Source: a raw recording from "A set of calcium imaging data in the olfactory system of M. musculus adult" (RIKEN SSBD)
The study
The authors use in vivo two-photon GCaMP imaging at several stages of the adult mouse olfactory system (sensory neuron cell bodies, their axon terminals in glomeruli, and mitral/tufted cells) to compare activity during nasal airflow (natural breathing, artificial sniffing or continuous flow) and during odors at several dilutions.

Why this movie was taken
It is one of a series of short scans of the dorsal bulb recording ongoing activity, with no odor listed. The file name points to a Figure 2D; its exact role there is not stated. Mitral/tufted cell dendrites in glomeruli express GCaMP3 (brighter when calcium rises) in an anesthetized mouse. Both panels show the same 509 x 56 µm strip, 0.66 µm per displayed pixel. Top: fluorescence in gray, lightly smoothed. Bottom: dF/F against the whole-movie mean, blurred by 5 µm: black no change, red to yellow to white increases, blue to cyan decreases. So colours are relative to this recording's own average, not to a quiet baseline. 120 frames, 0.061 s apart, 0.0 to 7.3 s. There is no breathing trace, so sniff times and airflow condition are unknown. Motion and bleaching are not corrected; individual glomeruli are not labelled.

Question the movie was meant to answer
Without a listed odor, does calcium in mitral/tufted dendrites change over time, and if so where in the strip and with what timing?

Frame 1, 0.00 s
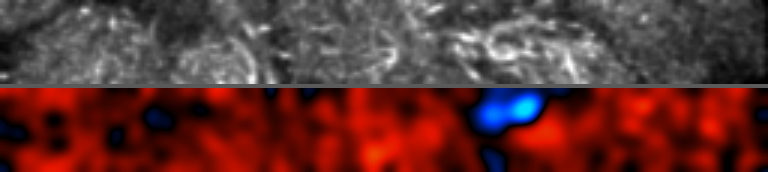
Mitral and tufted cells, the bulb's output neurons, each send an apical dendrite into a glomerulus, where its tuft meets axons from sensory neurons that share one odorant receptor. Sensory glutamate depolarizes these tufts, periglomerular interneurons restrain them, and calcium enters through voltage-gated channels and glutamate receptors; GCaMP3 reports that calcium over a few hundred milliseconds. In other work, nasal airflow alone can drive this pathway, partly because olfactory sensory neurons are mechanosensitive, and breathing often paces the tufts. With no odor listed, the recording asks whether such ongoing drive appears here, and in which glomeruli.

The resting fluorescence shows rounded territories of fine neuropil, probably separate glomeruli, including a compact one with a bright rim and a larger one full of thick, looping dendrites. Within that looped tuft, a two-lobed patch about 50 µm across sits clearly below its own recording average, so these dendrites must be brighter at some later time. Most other neuropil is slightly above average. That could be the tail of a shared, perhaps breath-linked, activation, but indicator not yet bleached would look the same. Because the low patch borders a raised one among sharply contrasted dendrites, tissue movement could also contribute; one frame cannot separate it from low calcium.

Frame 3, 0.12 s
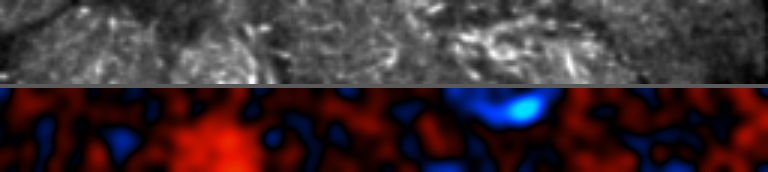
The mitral/tufted tuft of one glomerulus is now gaining calcium while its neighbours are not. In the compact, bright-rimmed glomerulus, GCaMP3 climbs from about 6% to nearly 10% above its average by 0.06 s and holds at 0.12 s, filling a territory about 55–60 µm wide and roughly matching the glomerular outline. This is what shared excitation within one glomerulus would produce: sensory axons of one receptor type release glutamate, and the tufts they contact depolarize together, helped by dendritic coupling. Airflow-driven input is one possible source, but without a breathing trace so is spontaneous activity. The even rise argues against sideways tissue movement, though not against a small focus shift.

Elsewhere, the mild elevation falls to a patchwork near average within 0.12 s. The recording average is not a resting level, so this could be the end of a shared calcium pulse as well as a brief brightness change at scan onset. The low patch in the looped tuft lies along one thick dendrite and persists after its raised neighbour fades, while the surrounding dendrites stay within about 0.3 µm of their place; that weakens the movement explanation.

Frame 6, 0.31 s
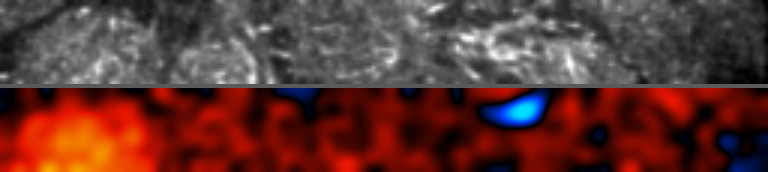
The next glomerulus along is now activated while the compact one quiets, so mitral/tufted tufts here do not all fire together. In the broad glomerulus at the strip's end, GCaMP3 starts rising along one edge at 0.18 s. By 0.31 s it fills a territory about 90 µm wide, more strongly than the compact glomerulus did, while that one falls close to its surroundings. The side facing the compact glomerulus was still below average at 0.18 s, which argues against excitation spreading from it. More likely, each tuft is driven by its own receptor-specific axons. In other work, glomeruli differ in latency within a sniff, but independent bursts would look similar. The dendrites keep their shape and place, so sideways movement is unlikely to be the cause.

The middle glomerulus dips slightly at 0.18–0.25 s, while the deeper part of the looped tuft is already rising to a small peak of its own at 0.25 s; the middle one then recovers by 0.31 s. Lateral inhibition is possible, but inputs arriving at different latencies would look the same, and one sequence cannot decide. The low patch along the thick dendrite persists, reduced to one lobe.

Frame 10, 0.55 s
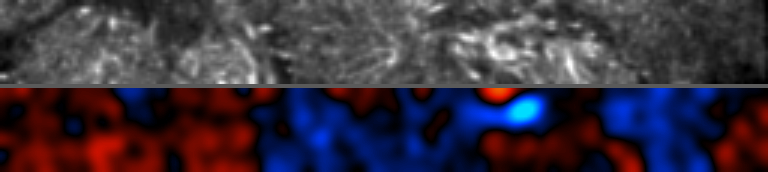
The broad glomerulus completes a brief calcium transient: its mitral/tufted tufts peak at about 0.37 s, with GCaMP3 brightest in one part of the territory, then fall close to average by 0.55 s except for a small remnant. Rise and fall each take roughly 0.2 s, so the drive was probably a short burst of sensory input, cut off as that input ended and perhaps as periglomerular inhibition set in. Calcium extrusion and GCaMP3 unbinding would limit the fall. One transient cannot show whether breathing paces it.

The compact glomerulus stays only mildly raised, while the middle glomerulus and the neuropil beyond the looped tuft, which had peaked weakly at 0.31–0.37 s, sink below average by 0.55 s. That could be decay after a brief input, a shared lull or inhibition, though a small focus change could contribute.

The looped tuft keeps its low patch along the thick dendrite. A raised rim appears beside it by 0.49–0.55 s, but the patch stays about equally low as the rim brightens, and the surrounding dendrites hold within about 0.3 µm. The two therefore do not look like one process sliding sideways.

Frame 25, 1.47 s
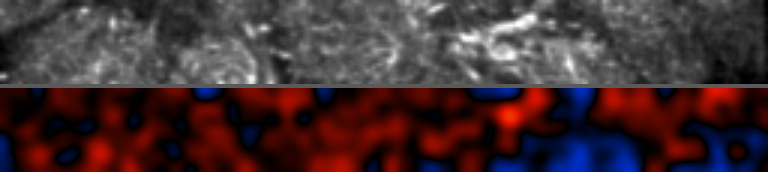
The broad glomerulus fires again, and alongside it a faster, staggered beat appears in other tufts. The broad glomerulus is close to average at 0.74 s, raised across most of its territory by 0.86 s, still high at 0.98 s and back near average by 1.10 s. Repetition in the same outline makes a real burst of shared, receptor-specific input more likely. Its peaks lie about 0.55 s apart, with no comparable third burst by 1.47 s; the compact glomerulus joins only weakly.

The looped tuft's deeper part has meanwhile pulsed at about 0.25, 0.55, 0.98 and 1.29 s, and the middle glomerulus at 0.37, 0.67, 1.10 and 1.41 s, each time roughly 0.12 s later. Steps near 0.35 s fit breathing, which runs at 2–4 Hz in anesthetized rodents and entrains these cells without odor (PMC7378796). A fixed lag would follow if each receptor's axons fire at their own point in a breath. The broad bursts do not keep this beat.

By 1.17 s the thick dendrite in the looped tuft has passed from low to raised. It keeps its shape while sharp dendrites a few micrometres away keep their brightness and place, so slowly rising calcium in this dendrite fits better than a tissue shift; focus along it remains possible.

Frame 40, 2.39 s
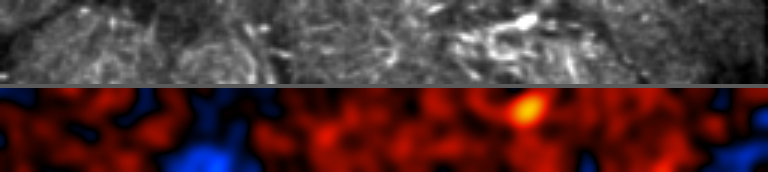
The compact glomerulus gives a brief pulse of its own while the broad glomerulus stays quiet. Its mitral/tufted tufts are near average at 2.09 s, raised through the glomerular outline at 2.21–2.27 s, and below average by 2.39 s. Local receptor-specific input could do this; the average is not a resting level, so falling below it need not exceed what calcium clearance allows. The broad glomerulus shows one weak rise in its deeper part at 1.53 s and then only patches, which weakens regular pacing of that glomerulus at 0.5–0.6 s.

The faster beat continues: the looped tuft's deeper part peaks near 1.66, 2.02 and 2.33 s, and the middle glomerulus near 1.66, 2.02 and 2.45 s. The widespread dips between them therefore recur about every 0.35 s, as breath-paced input would, although breathing movement is not excluded.

In the looped tuft, the thick dendrite is now almost twice as bright along its core as at the start, strongest near one end at 2.39 s. It remains high at 1.96 s while the middle glomerulus and far neuropil dip, so it hardly follows the beat. Its neighbours change by only a few percent and its outline does not move, so sustained calcium in one dendrite, probably one cell's, is the best reading.

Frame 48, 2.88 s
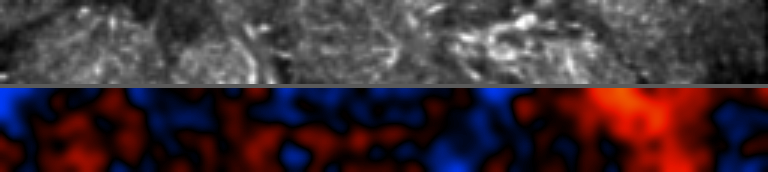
A territory beyond the looped tuft now gives its strongest pulse so far, so its mitral/tufted dendrites probably form a separate glomerulus with their own input. GCaMP3 there is mostly below average at 2.64 s, patchy at 2.70 s, clearly raised by 2.82 s and still high at 2.88 s, across about 80 µm. It had risen before, near 1.04, 1.41 and 2.39 s, but only about half as strongly. The broad, compact and middle glomeruli stay near average or mixed, so a general brightening cannot explain the pulse. A burst from one receptor-specific set of sensory axons is likely, and it falls on the established beat, which favours breath-linked drive of variable strength. The dark border and small bright spot beside the territory keep their place, arguing against sideways movement.

Before this, most of the strip dips at 2.58–2.64 s, while the looped tuft's deeper part reaches its low earlier, at 2.52 s, and is already rising. This is the same staggered cycle, about 0.37 s after the previous one. Through it the thick dendrite of the looped tuft stays raised and then fades gradually toward average by 2.88 s, a smooth local decline that supports slow calcium in that dendrite.

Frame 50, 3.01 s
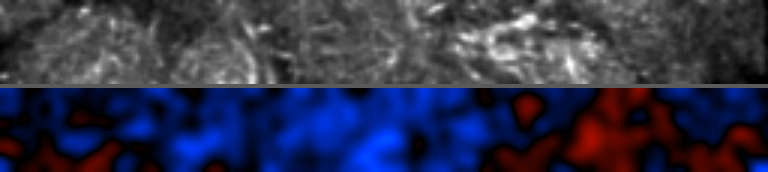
The glomerulus beyond the looped tuft is quieting, so its mitral/tufted dendrites seem to have received a brief burst rather than sustained drive. GCaMP3 there is strong at 2.88 s, clearly weaker at 2.94 s and only patchily raised by 3.01 s. Ending sensory input, perhaps with periglomerular inhibition, would let calcium fall. The territory still stands above its neighbours, consistent with leftover calcium.

The compact and middle glomeruli sink below average over the same interval, reaching their low at about 3.01 s. That is 0.37 s after the middle glomerulus's previous low, so this is the falling part of the recurring beat rather than an isolated dip. Lower sensory drive between breaths would produce it; lateral inhibition from the active glomerulus is not needed.

The dip is deepest in the middle glomerulus and slight in the looped tuft, whose deeper part reached its own low at 2.94 s and is already turning. That difference in timing argues against a uniform loss of light. A small spot at the end of the thick dendrite stays raised, again apart from the beat.

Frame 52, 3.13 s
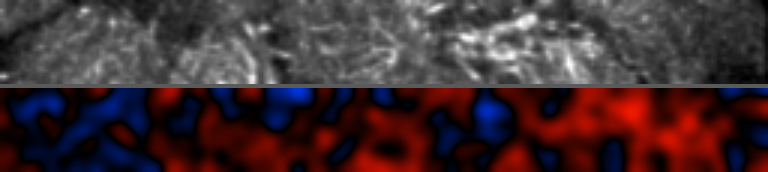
The glomerulus beyond the looped tuft is raised again, apparently by a second burst of sensory input on the next beat. GCaMP3 there recovers by 3.07 s and is strong across most of the territory at 3.13 s, about 0.31 s after its peak at 2.82 s. Its first burst faded as the strip reached its shared low near 3.01 s, so calcium in these mitral/tufted dendrites probably fell and rose again, with some left over in between.

The looped tuft brightens first, at 3.07 s, weakly and in patches. The compact and middle glomeruli are still mostly low then and reach slightly above average by 3.13 s, while the broad glomerulus stays mixed. This is the order seen in earlier cycles, with the looped tuft's deeper part leading the middle glomerulus. Receptor-specific latencies within a breath would produce such an order. Breathing also moves tissue, and depth changes are not measured, but sideways displacement stays within about 0.2 µm and cannot account for several-percent changes over whole glomeruli. The far glomerulus's excess over its neighbours remains good evidence for local activity.

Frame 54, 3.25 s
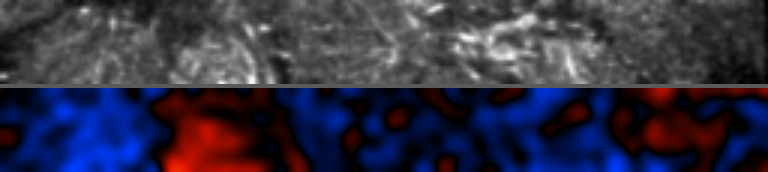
The compact glomerulus now fires its strongest burst since the opening one, as the glomerulus beyond the looped tuft quiets. Its mitral/tufted tufts are only weakly raised at 3.13 s, but GCaMP3 jumps across much of the bright-rimmed territory by 3.19 s and stays high at 3.25 s. Because it stays high while most of the strip sinks below average, local calcium entry is more likely than shared flicker; a synchronous volley from its own sensory axons would explain the abrupt onset. Recurrence in the same outline also makes its 2.21 s pulse more credible as activity.

The far glomerulus loses most of its excess by 3.19 s, keeping a small raised patch that fits residual calcium after the input ended. The broad glomerulus becomes widely low by 3.25 s. Lateral inhibition from its active neighbour is possible, but it was already partly low before the burst. The middle glomerulus and looped tuft sink too: the tuft's deeper part reaches its low at 3.25 s, about 0.31 s after its last one at 2.94 s. That keeps the beat, so the compact glomerulus seems to peak late in a cycle, when the others are falling.

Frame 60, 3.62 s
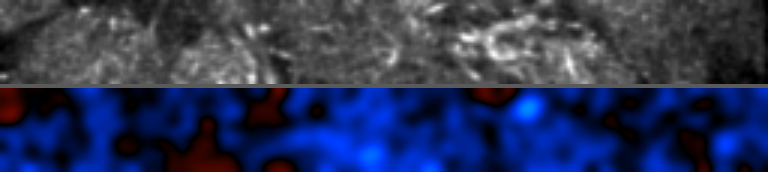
The compact glomerulus ends its burst almost at once and no neighbour takes over at comparable strength, so the mitral/tufted tufts return to mostly weak, mixed activity. Its GCaMP3 excess shrinks to a remnant by 3.31 s, is gone by 3.37 s and sits below average at 3.44 s. The middle and far glomeruli also reach a low near 3.31–3.37 s, on the recurring beat, so the ending combines the close of its own input with a shared decline. Falling below the recording average is not falling below rest, so calcium clearance remains a reasonable explanation, though noise may sharpen it.

The broad glomerulus recovers from its low to scattered patches at 3.44 s, without filling its outline, then dips again. That recovery is shared with the looped tuft and beyond, so release from inhibition is not needed to explain it. The far glomerulus stays modestly raised at 3.50 s as others sink, possibly a weak local response.

In the looped tuft, the thick dendrite that was raised for about two seconds is now below average, from 3.31 s on, and a low patch marks its length. It declines smoothly through the faster swings, as slow loss of calcium from that dendrite would produce.

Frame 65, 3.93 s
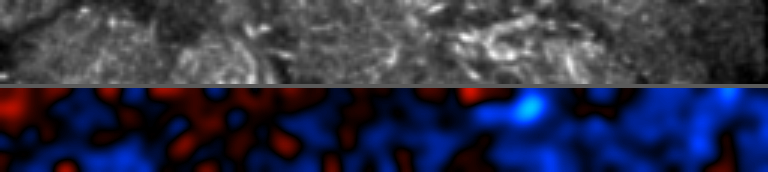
The mitral/tufted tufts pass through a quiet stretch, with no glomerulus filling its outline as the earlier bursts did. GCaMP3 falls below average along almost the whole strip by 3.68 s, most deeply in the middle glomerulus, then returns to a near-average patchwork by 3.80–3.86 s. The low comes 0.31–0.37 s after the previous one, so it is a deeper than usual trough of the recurring beat. Weaker sensory drive would lower calcium in many tufts at once; bleaching or a slight focus change could add to it. The looped tuft's deeper part still gives a weak pulse at 3.74 s, while the middle glomerulus is low, so the staggered order persists. By 3.93 s the far glomerulus beyond the looped tuft is mostly low while the compact and broad ones stay weakly mixed; this is too small and brief to call inhibition.

In the looped tuft, the thick dendrite stays low through both dip and recovery, so it is independent of the shared beat. Its neighbours keep their brightness and position, which favours low calcium in that one dendrite over tissue displacement.

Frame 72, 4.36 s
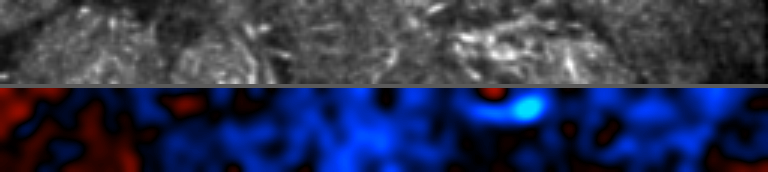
The mitral/tufted tufts stay mostly quiet, and the broad glomerulus is the only one to keep even a weak excess beyond the beat. Its GCaMP3 is raised in patches near 4.0 s, mixed at 4.17 s and patchily raised again by 4.29–4.36 s, without filling its outline as in its first two bursts. Weak, unsynchronized input to some of its dendrites is possible, but the patches move between frames and part of the signal lies at the strip's edge, so noise is as likely.

The looped tuft's deeper part gives another pulse at about 4.11 s, roughly 0.37 s after the last, while the compact glomerulus slips below average. The middle and far glomeruli, briefly less low around 4.11–4.17 s, are low again by 4.29–4.36 s. Less sensory drive would make their share of the beat this weak, and bleaching could lower all of them; no strong neighbour is active to suggest lateral inhibition.

The thick dendrite in the looped tuft stays low and deepens slightly, to about its brightness at the start of the recording, steady while its surroundings fluctuate. Low calcium in that dendrite fits better than movement, since nothing around it shifts.

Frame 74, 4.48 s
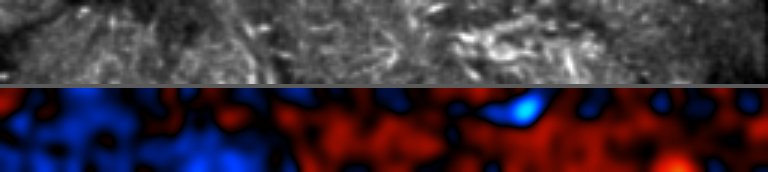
The next beat splits the mitral/tufted tufts into two groups: the middle glomerulus, the looped tuft and the glomerulus beyond it rise modestly, while the compact and broad ones fall or stay low. GCaMP3 increases first in the looped tuft's deeper part and in patches beyond it at 4.42 s, while the middle glomerulus is still low. That one joins by 4.48 s, when a small focus in the far glomerulus is strongest.

The order is the one seen in earlier cycles, with the deeper looped tuft leading the middle glomerulus by about one frame or two. Staggered sensory input within a breath would produce it, and the compact glomerulus, which tends to peak late, would then be low at this moment without any lateral inhibition. A slight recurring focus change with each breath is not excluded, but uniform flicker cannot explain opposite signs. The far focus may be local calcium, but one frame is not enough.

The broad glomerulus's weak excess has vanished, which favours noise over the input I considered at 4.36 s. The thick dendrite's low patch shrinks along its length but persists amid the rise, so this dendrite scarcely takes part in the beat.

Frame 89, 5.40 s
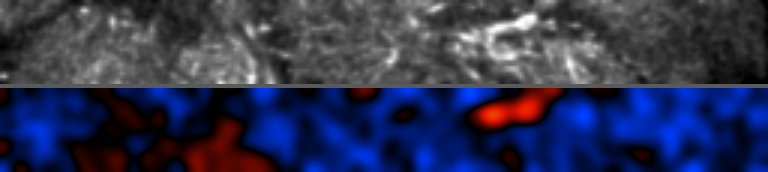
The mitral/tufted tufts of the broad and middle glomeruli activate together, while the compact glomerulus between them stays mostly low. GCaMP3 is mixed or low in the broad territory at 4.78 s, fills much of both outlines by 4.91 s, and is near or below average by 5.09 s. The quiet glomerulus between them argues against uniform brightening or excitation spreading between neighbours; two receptor-specific inputs arriving together, perhaps with one breath, could do it. It is the broad glomerulus's first outline-filling burst since about 1 s, so any breath drive to it must vary greatly in strength.

The middle glomerulus pulses again at 5.21 s, at least as strongly, 0.3 s after the last and without the broad one. The looped tuft's deeper part precedes it at 5.15 s, and the compact glomerulus follows weakly at 5.27–5.34 s, so the rise travels in the usual order before most neuropil dips by 5.40 s.

The thick dendrite, low since about 3.3 s, passes through average near 5.0 s and is clearly raised along its length by 5.40 s. This second local rise, again without change of shape or place, makes slow calcium in that dendrite more credible. The far focus at 4.48 s did not persist in place, so it was probably noise.

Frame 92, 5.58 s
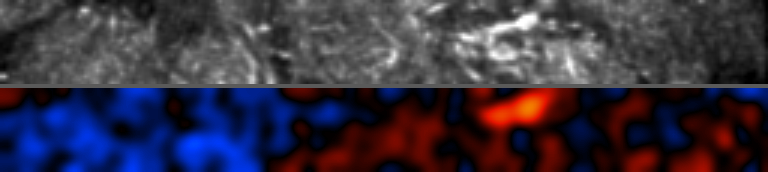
The mitral/tufted tufts split again into the two groups seen at 4.48 s, and in the same order. After a shared low at 5.46 s, GCaMP3 rises first in the looped tuft and its neighbouring neuropil at 5.52 s, in a dome that roughly follows the bright dendrites. By 5.58 s the middle glomerulus and patches of the far one have joined, while the looped tuft's deeper part weakens. The compact glomerulus loses its mild excess by 5.46 s and, like the broad one, is clearly low at 5.58 s.

This fits receptor-specific input latencies within a breath: the two splits are 1.1 s apart, about three steps of 0.35 s, and the looped tuft's deeper part has also pulsed at the steps between. Its fade as the middle glomerulus rises is then the expected lag, not a sign of tilt, although a depth change with each breath could add to it. Lateral inhibition of the quiet pair is possible but not required.

The thick dendrite stays raised throughout, strongest near one end at 5.58 s. Lying right beside the pulsing dome without following it, it argues against focus change as the source of either signal.

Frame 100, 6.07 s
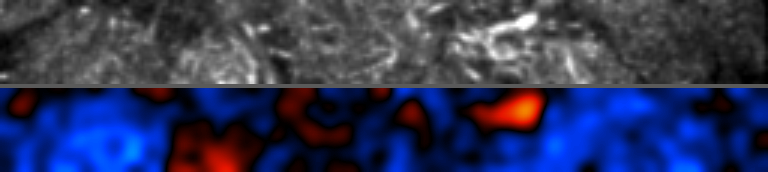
The middle and compact glomeruli activate in turn, so their mitral/tufted tufts are not following a single shared swing. In the middle glomerulus GCaMP3 peaks at 5.64 s, stays weakly raised at 5.77 s, breaks into patches by 5.83 s and then pulses again at 5.95 s, 0.3 s after the first. The looped tuft's deeper part peaks just before each, near 5.52 and 5.89 s.

The compact territory is low at 5.64 s, patchy by 5.89 s and filled by 6.01 s, one frame after the middle glomerulus's second peak, then partly fades by 6.07 s while both the broad and far glomeruli sink. A volley from its own sensory axons, arriving later in the same breath, could explain this. Lateral inhibition of the broad glomerulus is possible, but it was low beforehand.

The looped tuft's thick dendrite stays strongly raised throughout, little affected by these swings, and reaches about the same brightness as in its first high period. Slow calcium in one dendrite, probably of one cell, remains the better explanation, since the sharp dendrites around it neither brighten nor shift.

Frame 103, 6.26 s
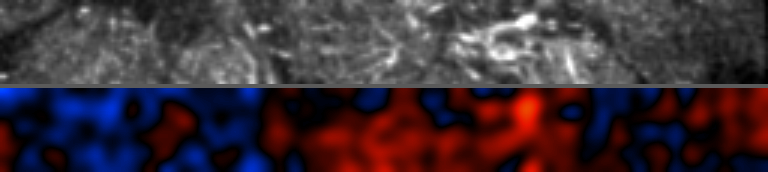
The middle glomerulus and looped tuft now rise together while the broad glomerulus stays low, a clear repeat of the split seen at 4.48 and 5.58 s. The compact glomerulus loses most of its GCaMP3 excess by 6.20 s, as the looped tuft's deeper part and the neuropil bordering the middle glomerulus rise first. By 6.26 s the rise fills most of the middle territory and continues into the looped tuft without a gap.

The three splits are about 1.1 and then 0.7 s apart, which are three and two steps of the same 0.35 s beat. Recurrence in one order on a steady beat is what receptor-specific inputs with different latencies within a breath would produce in these mitral/tufted tufts. Where two outlines merge, blur between neighbours a frame apart in timing is enough; a small depth change with breathing cannot be excluded. The far glomerulus is only patchily raised, and the dim strip end beyond it is too noisy to interpret.

The thick dendrite's strongest spot weakens slightly as its surroundings brighten, so it still does not follow the beat, as expected if slow calcium in one cell is now declining.

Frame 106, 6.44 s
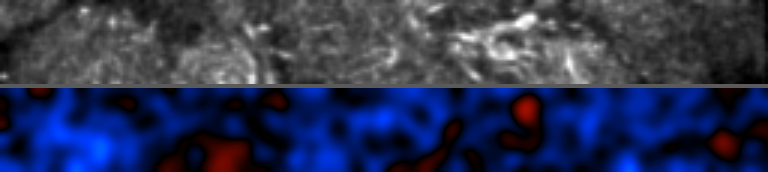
The shared rise in the middle glomerulus and looped tuft ends on the falling part of the beat, leaving most mitral/tufted tufts below average and only the compact glomerulus starting to rise. GCaMP3 still fills much of the middle territory at 6.32 s, but by 6.38 s, one frame later, it is patchy and mostly low. The whole change is about 6%, across an average that is not a resting level, and similar falls have closed earlier cycles. Loss of calcium as sensory drive pauses between breaths is therefore plausible, although noise or a small focus change may sharpen the step.

The broad glomerulus, already low, sinks further; the middle one falls with it, so lateral inhibition by an active middle tuft does not explain the drop. In the compact glomerulus, the deeper part rises at 6.44 s against this dip, as it did after the middle one faded near 6.0 s. Local sensory input arriving late in the cycle would do this, but one frame is thin evidence.

The thick dendrite's end stays raised but shrinks and weakens gradually, fitting a slow fall of calcium in that dendrite.

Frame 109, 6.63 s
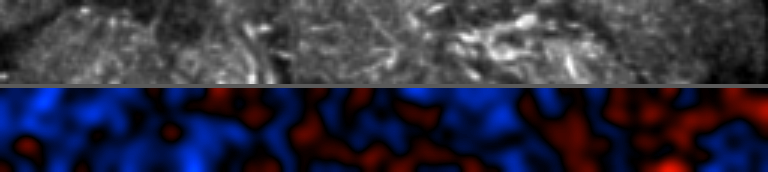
The compact glomerulus carries its rise through to 6.56 s while its neighbours stay low, so its mitral/tufted tufts may have received a brief volley of their own. The GCaMP3 excess that began in its deeper part at 6.44 s is strongest there at 6.50 s and weaker but wider at 6.56 s. Three successive frames support the local input I called thin evidence, and the timing, in the trough of the middle glomerulus, fits its usual late place in the cycle. The signal also spills beyond the bright rim and the territory is below average by 6.63 s, so noise or a focus change may contribute to the abrupt end.

The broad and middle glomeruli remain low until 6.56 s, then partly recover as the compact one falls. Release from lateral inhibition is possible, but both were low before its rise, and the next beat is due: the looped tuft's far side is already modestly raised at 6.56–6.63 s, merging with patchy rises beyond.

The thick dendrite's raised end shrinks and is gone by 6.63 s, after more than a second above average. That slow decline, without movement of its neighbours, fits the end of a second calcium rise in this dendrite.

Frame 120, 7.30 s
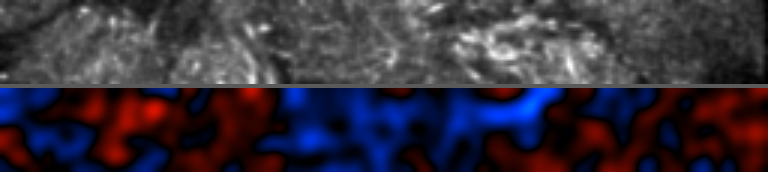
The broad and compact glomeruli now activate together while the middle glomerulus stays low. After mostly low values at 6.87–6.99 s, GCaMP3 rises at 7.05 s in the broad glomerulus's side nearer the compact one. By 7.18 s it fills much of both territories, and a weaker, patchy excess remains at 7.30 s. Such persistence fits mitral/tufted calcium driven by two sets of sensory axons. The looped tuft's deeper part is at its regular low at 7.12 s and recovers by 7.30 s, but the middle glomerulus stays low, so its share of the beat has lapsed; lateral inhibition is unnecessary because it was already low.

The thick dendrite sinks further below average from about 6.99 s, again unlike the shared beat: its second slow calcium rise has ended.

Over the whole recording, the looped tuft's deeper part keeps a steady beat of about 2.9 Hz, the middle and far glomeruli follow about 0.08 s later, and the compact one more loosely about 0.13 s after those. That rate lies within anesthetized breathing (PMC7378796), so breath-paced input is likely, though no breathing trace confirms it. The broad glomerulus's bursts do not keep the beat and may be independent.

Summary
Mitral and tufted cells extend dendritic tufts into glomeruli, where sensory axons sharing one odorant receptor excite them and periglomerular interneurons restrain them. Tufts in one glomerulus should therefore brighten together when their input arrives, as calcium entry raises GCaMP3 fluorescence.

Three kinds of change appear. First, a steady beat of about 2.9 Hz (every 0.35 s, roughly ±3–4%) runs through the whole recording. The looped tuft's deeper part leads, the middle and far glomeruli follow about 0.08 s later, and the compact one more loosely about 0.13 s after them. Second, stronger local bursts stand out: the broad glomerulus near 0.37 and 0.92 s, with a weaker one at 4.91 s; the compact glomerulus near 0.1, 2.2, 3.2, 6.0 and 6.5 s; and the far glomerulus at 2.82 and 3.13 s. Third, one thick dendrite in the looped tuft rises and falls slowly, becoming about 1.7 times as bright in its high periods as in its low ones.

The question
Yes. Without a listed odor, GCaMP3 fluorescence in mitral/tufted dendrites changes, in different places and with different timing. The beat's rate lies within the 2–4 Hz of anesthetized rodent breathing, and these cells lock to it without odor in other work (PMC7378796). Three other scans of the series show nearly the same rate, with strength differing sharply between territories. Breath-paced airflow input is therefore the likely cause, but without a breathing trace natural breathing cannot be told from another airflow rhythm, nor its pacing proved. Sideways displacement stays below about 0.3 µm and cannot produce these changes. Depth movement is not measured, but the thick dendrite hardly shows the beat while sharp dendrites beside it do, which argues against focus change as its main source. The broad glomerulus does not keep the beat reliably, so its bursts may be spontaneous or driven by only some breaths. Slow decline along the strip may include bleaching.

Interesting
1. The thick dendrite alternated slowly: low at 0–1 s, raised about 1.3–3.2 s, low about 3.3–4.9 s, raised about 5.0–6.8 s, then low again. Dendrites a few micrometres away changed by only a few percent and nothing moved, so slow calcium in one cell's dendrite is more likely than focal drift; confidence is moderate, and its cause is unknown. A calcium-insensitive red label with volumetric imaging would settle it, and a simultaneous recording from that cell would show whether firing follows.

2. Glomeruli peaked at different, repeatable points of one shared cycle, so the apparent opposition of the compact glomerulus to the middle glomerulus and looped tuft (4.48, 5.58, 6.26 s) needs only a lag, not lateral inhibition. This could carry receptor identity as timing. Tests: record breathing, change the rate with artificial sniffing, then use continuous flow or naris closure, which should abolish the beat; local blockade of GABA receptors would show how much inhibition sets the lags.

3. The broad glomerulus fired its strongest bursts off the beat and then mostly fell quiet. This could reflect spontaneous firing of its sensory axons or fading input. Longer recordings, with naris closure to remove airflow, would distinguish them.

